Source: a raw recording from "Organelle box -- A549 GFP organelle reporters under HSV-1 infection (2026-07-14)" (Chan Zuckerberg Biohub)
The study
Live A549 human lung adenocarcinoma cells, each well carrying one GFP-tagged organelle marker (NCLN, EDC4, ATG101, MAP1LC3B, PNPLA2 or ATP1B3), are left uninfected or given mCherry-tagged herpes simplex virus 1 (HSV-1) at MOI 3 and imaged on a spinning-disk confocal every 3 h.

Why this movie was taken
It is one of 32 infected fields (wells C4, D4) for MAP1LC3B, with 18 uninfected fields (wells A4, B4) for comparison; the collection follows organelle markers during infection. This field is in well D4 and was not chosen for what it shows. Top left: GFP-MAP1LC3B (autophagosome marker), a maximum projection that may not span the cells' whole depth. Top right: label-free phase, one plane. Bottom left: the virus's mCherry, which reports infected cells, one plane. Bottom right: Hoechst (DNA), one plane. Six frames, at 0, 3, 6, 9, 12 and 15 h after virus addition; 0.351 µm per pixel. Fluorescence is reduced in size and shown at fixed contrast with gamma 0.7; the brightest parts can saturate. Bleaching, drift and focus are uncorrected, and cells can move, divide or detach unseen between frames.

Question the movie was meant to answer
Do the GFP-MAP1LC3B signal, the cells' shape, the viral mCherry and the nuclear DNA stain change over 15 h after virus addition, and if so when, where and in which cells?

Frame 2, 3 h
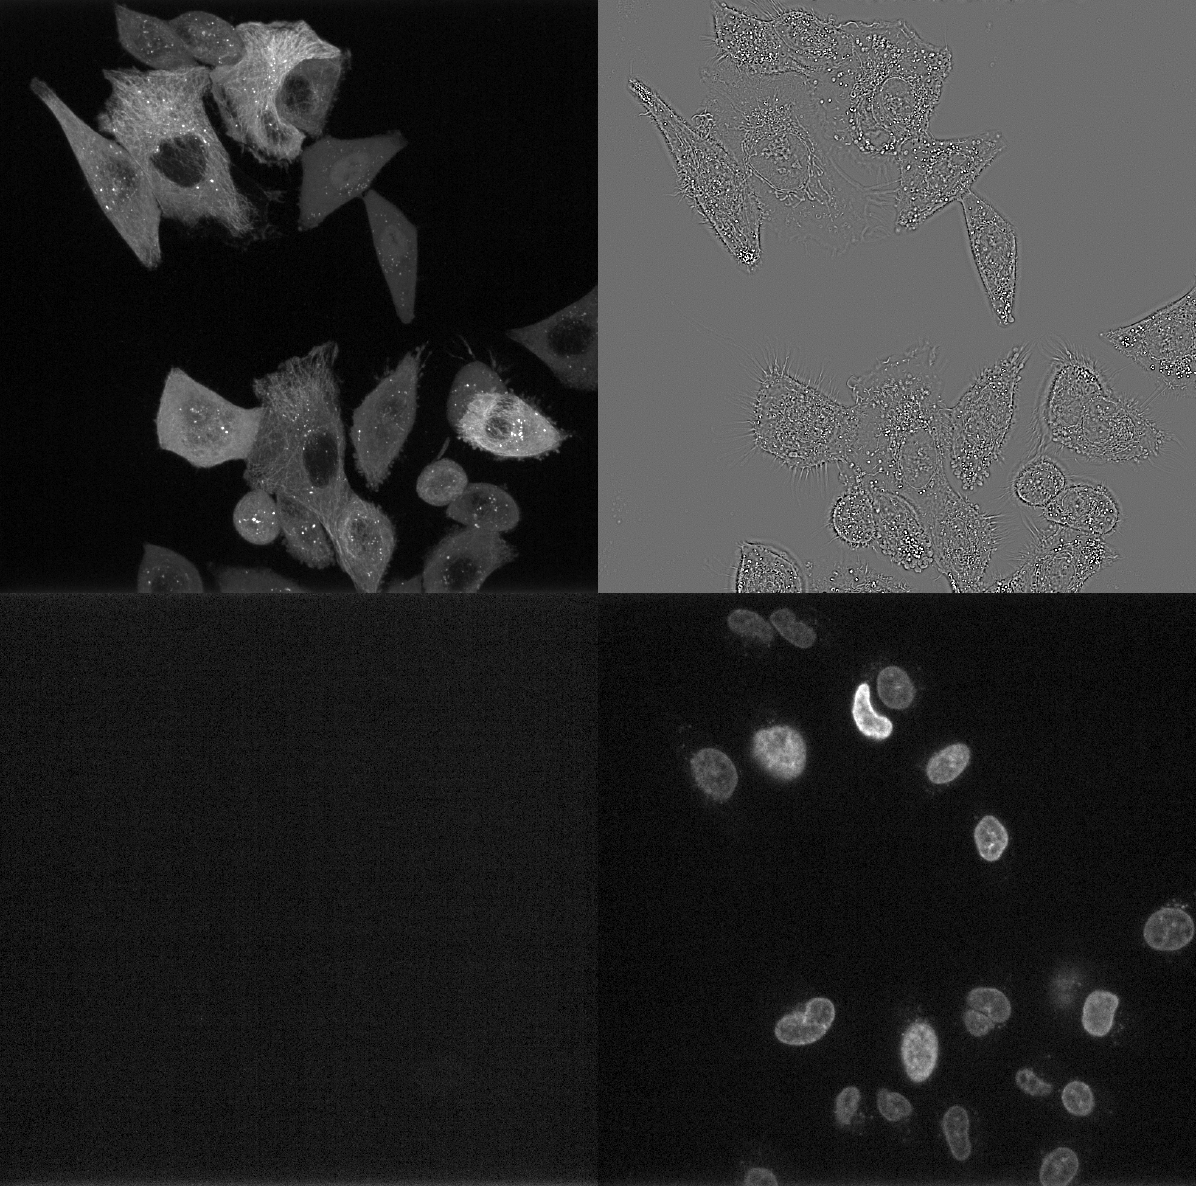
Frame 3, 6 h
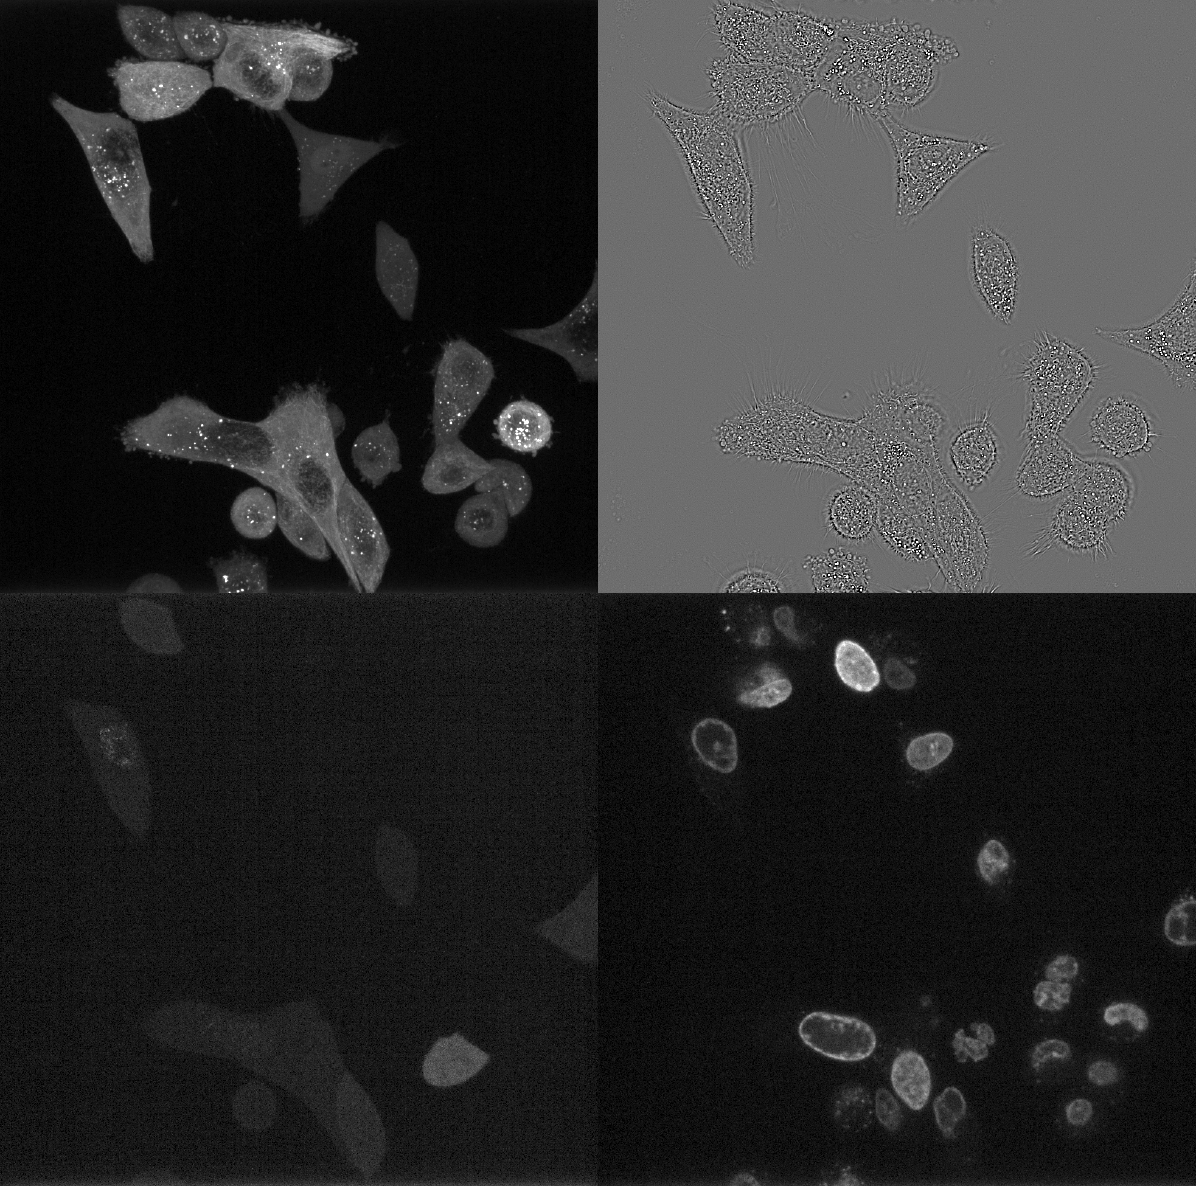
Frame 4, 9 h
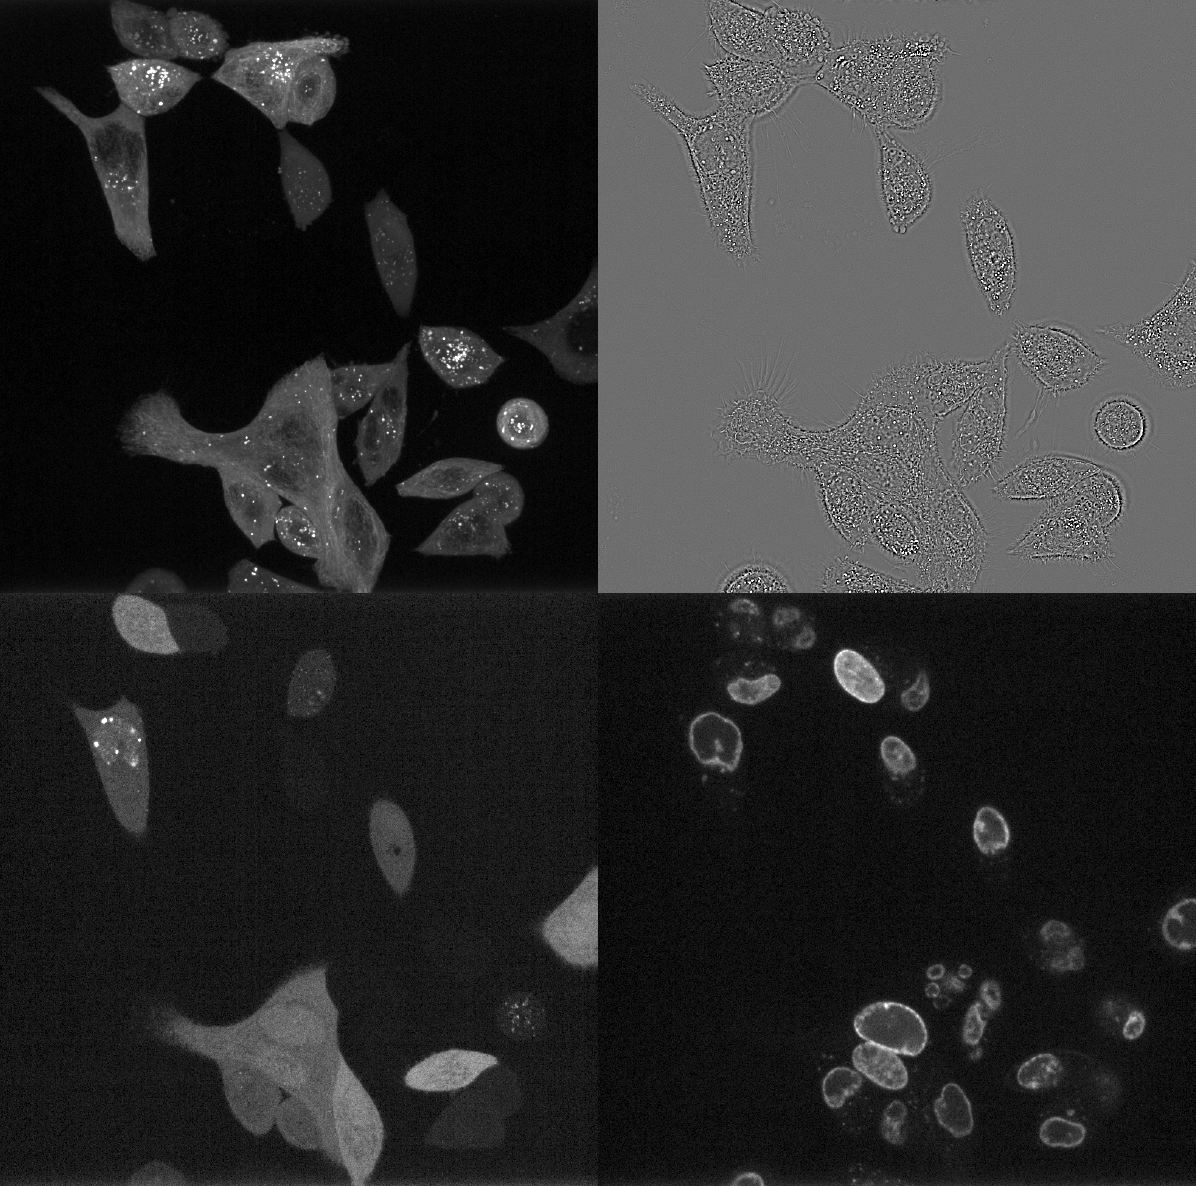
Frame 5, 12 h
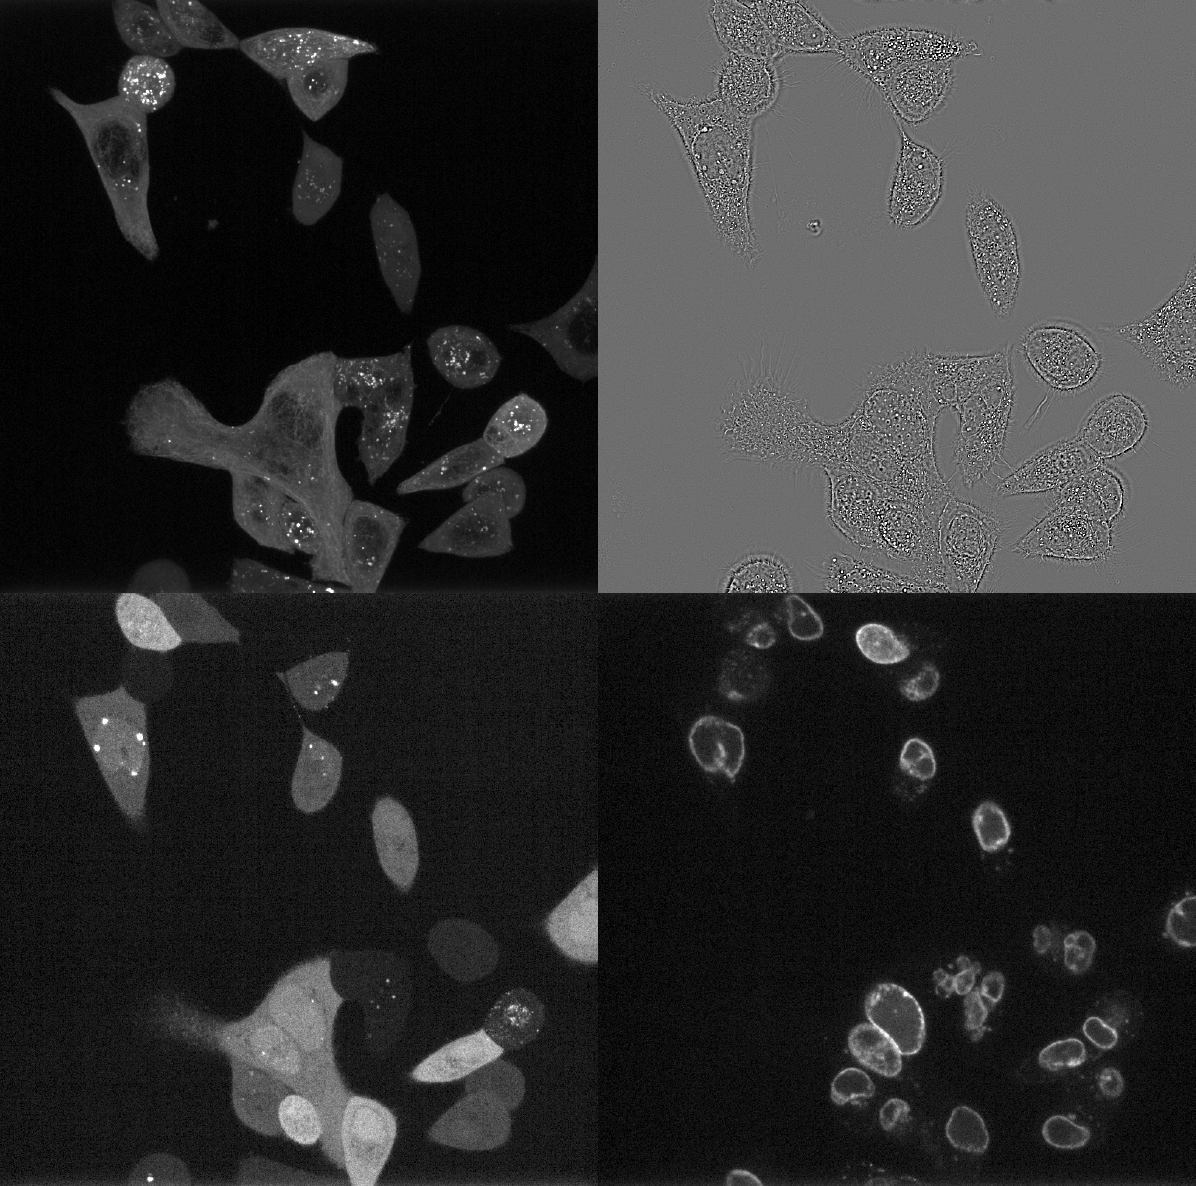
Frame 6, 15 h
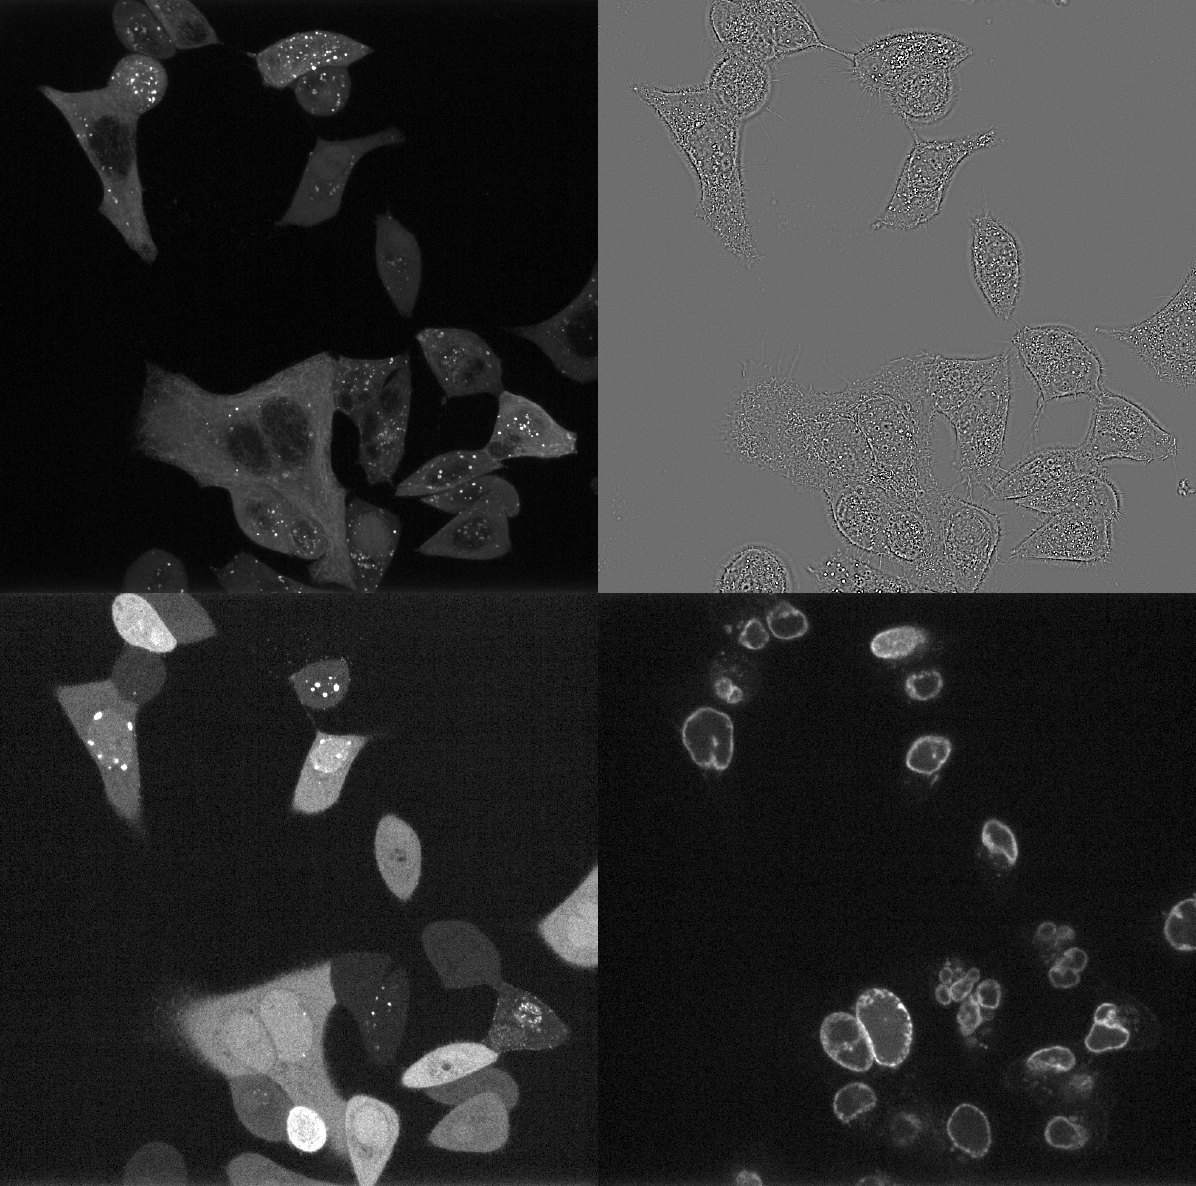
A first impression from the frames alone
Two nuclei in one apparently shared cytoplasm empty their chromatin hours apart. Seen: the left nucleus already has a chromatin rim around a dark centre at 6 h. The central nucleus is still textured at 9 h, when the two abut in cytoplasm of one mCherry level with no visible border. By 15 h both are emptied and rimmed. Known: HSV-1 replication compartments form in the nucleus and displace host chromatin. Inference: if the cells fused, both nuclei imported from one pool of viral proteins, so the lag would point to a nucleus-autonomous limit such as the number or timing of incoming genomes or genome silencing. The second nucleus could also have been seeded late. Fused cells would be a natural test of whether viral proteins or viral genomes set the pace.

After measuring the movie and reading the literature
Two nuclei in apparently fused cells change separately
In three of three apparently merged herpes-infected cells that were picked by eye and followed, one nucleus cleared its DNA to the edge at least 3 hours before its partner; why they differ was not tested.

First, what is missing. Nothing here labels membranes, viral genomes, ICP4 or ICP8, and I did not systematically count fused cells or compare lags with unfused pairs. Fusion and cause are therefore inferred.

HSV-1 replicates in the nucleus, and its growing replication compartments push host chromatin to the edge (PMC6832731). In the main movie two cells are separated by a GFP step at 3 h. At 6 h the step has gone and mCherry is equal (0.0159 and 0.0151; touching neighbour 0.0408). By 15 h their nuclei lie side by side in one outline. The left nucleus is emptied at 6 h (Hoechst centre/rim 0.30); the central one reads 0.75 at 6 h, 0.67 at 9 h and 0.46 at 15 h. The lag is at least 3 h.

Some measurements are less tidy. GFP is unequal at 6 h (0.174/0.251). Unrelated cells also match in mCherry at 6 h by chance (0.050-0.053), although they diverge by 9 h while this pair still matches (0.233/0.236). The left process is dimmer in mCherry at 12 h.

Two more events appear in field_C_4_12. So 3 of 3 followed events are out of step, but they were picked because they looked so, and other bodies seem to hold matching nuclei. None was noticed in two other infected movies. Two uninfected fields give 0 of 602 emptied nuclei-frames; infected fields reach 13 of 31.

Could the data format produce it? GFP is a maximum projection and may hide a border between overlapping cells, so the case rests on single-plane mCherry and Hoechst. A single plane could miss a slanting membrane or cut a nucleus off-centre; the two nuclei are adjacent, in focus and large, which makes this unlikely but not excluded. Gamma was undone; saturation was not checked in frames 5-6. Three-hour frames limit the lag and may hide the moment of fusion.

Cause is untested. A head start for one cell explains the main movie and event C, where a partner near mCherry background at 6 h is rimmed by 12 h (by eye). Only event A, 1 of 3, has a nucleus that stays filled for 9 h (0.81, 0.72, 0.77, 0.78), which favours a limit local to the nucleus: genomes, silencing or cell-cycle state (PMC5676043). I put that stronger reading at 0.3.

The nearest paper opened, PMC5671993, reports onset varying by over 3 h between separate cells. What remains new is unequal clearing between nuclei in apparently fused A549 cells, in three events. The record does not mention it, and searches found no precedent. Counting all fused cells in the 32 infected fields would be the next test.

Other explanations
1. Head start only (part of the explanation above): the left cell was infected earlier and the central nucleus follows a normal clock. For: unfused mCherry-positive cells here clear at times from 6 h to about 12-15 h; onset varies by over 3 h between cells (PMC5671993); 2 of 3 late nuclei catch up. Against: event A, 1 of 3. Sufficient account about 0.6.
2. Host-state difference between nuclei (cell cycle, ploidy, size). The left nucleus is bilobed and enlarges; cell-cycle markers predict viral onset (PMC5676043). Not tested; about 0.2.
3. No fusion, only overlapping cells with matching mCherry. For: GFP unequal at 6 h; chance mCherry matches occur at 6 h. Against: the pair still matches at 9 h while chance matches diverge; nuclei end side by side without a border; event C equalises from unequal. About 0.1.
4. Focal slice through the edge of the second nucleus. Against: adjacent, in focus, 240-281 µm², gradual change. No z-stack to exclude it; about 0.05.
5. Identity swap. Against: areas, and it needs an emptied nucleus to refill. About 0.03.
6. Binucleate by failed division. Against: separate GFP cells earlier. About 0.03.

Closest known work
NEAREST: PMC5671993 (opened, passages): onset of an mCherry HSV-1 reporter differs by more than 3 h between cells, and variation is ascribed mainly to virus-host interactions within the nucleus. Same: asynchronous onset, nucleus-level view. Differs: separate cells. Left as new: unequal chromatin clearing of nuclei within apparently fused cells over time, 3 events.
PMC6832731 (opened, passages): chromatin is displaced to the nuclear edge as replication compartments expand (about 4 h in Vero, after 7.5 h in B cells). Same clearing; no fused cells in the passages read.
PMC5161387 (opened, passages): few genomes initiate per cell and their number correlates with expression; searching it for syncytium, fusion and multinucleate terms returned nothing relevant.
PMC6546242 (opened, passages): replication compartments in one nucleus stay mostly separate; most start from single genomes.
PMC5676043 (opened, passages): cell-cycle state predicts onset of viral expression, in single cells.
PMC7948757 (opened, passages): high variation in infection stage between single cells.
PMC10535440 (abstract only, not opened): UL24 mutant gives syncytial plaques; HSV fusion is known.
PMC8537622 (abstract only, not opened): review of herpesvirus cell fusion.

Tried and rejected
A cytoplasm measurement with a background box over a cell at 3 h was discarded and redone in a check. A 6 h GFP profile in a check dips to 0.074 between the cells; the dip lies over the left nucleus and was not taken as a border. Automatic separation of touching nuclei failed at 12-15 h and was replaced by hand-placed discs and radial profiles. In event A the mCherry cytoplasm discs later differ (0.309/0.260 at 9 h, 0.320/0.265 at 12 h, 0.500/0.618 at 15 h), as in event C at 15 h (0.346/0.261); no border is seen there. Event A nuclear mCherry at 12-15 h is not used because of puncta.
Counterexamples not counted in the 3: a body in field_C_4_12 (x 430, y 520) has two nuclei emptied together at 9 h and a third, less cleared, appearing at 12 h, origin unclear; a C_4_6 body near x 415, y 310 seems to hold two similarly rimmed nuclei, not measured. So synchronous nuclei in one body may also occur. Not run because calls were used up: systematic count of fused cells, lag comparison with unfused pairs, centre/rim for event C, saturation in frames 5-6. Searches found no direct precedent; older virology outside open access may hold one.

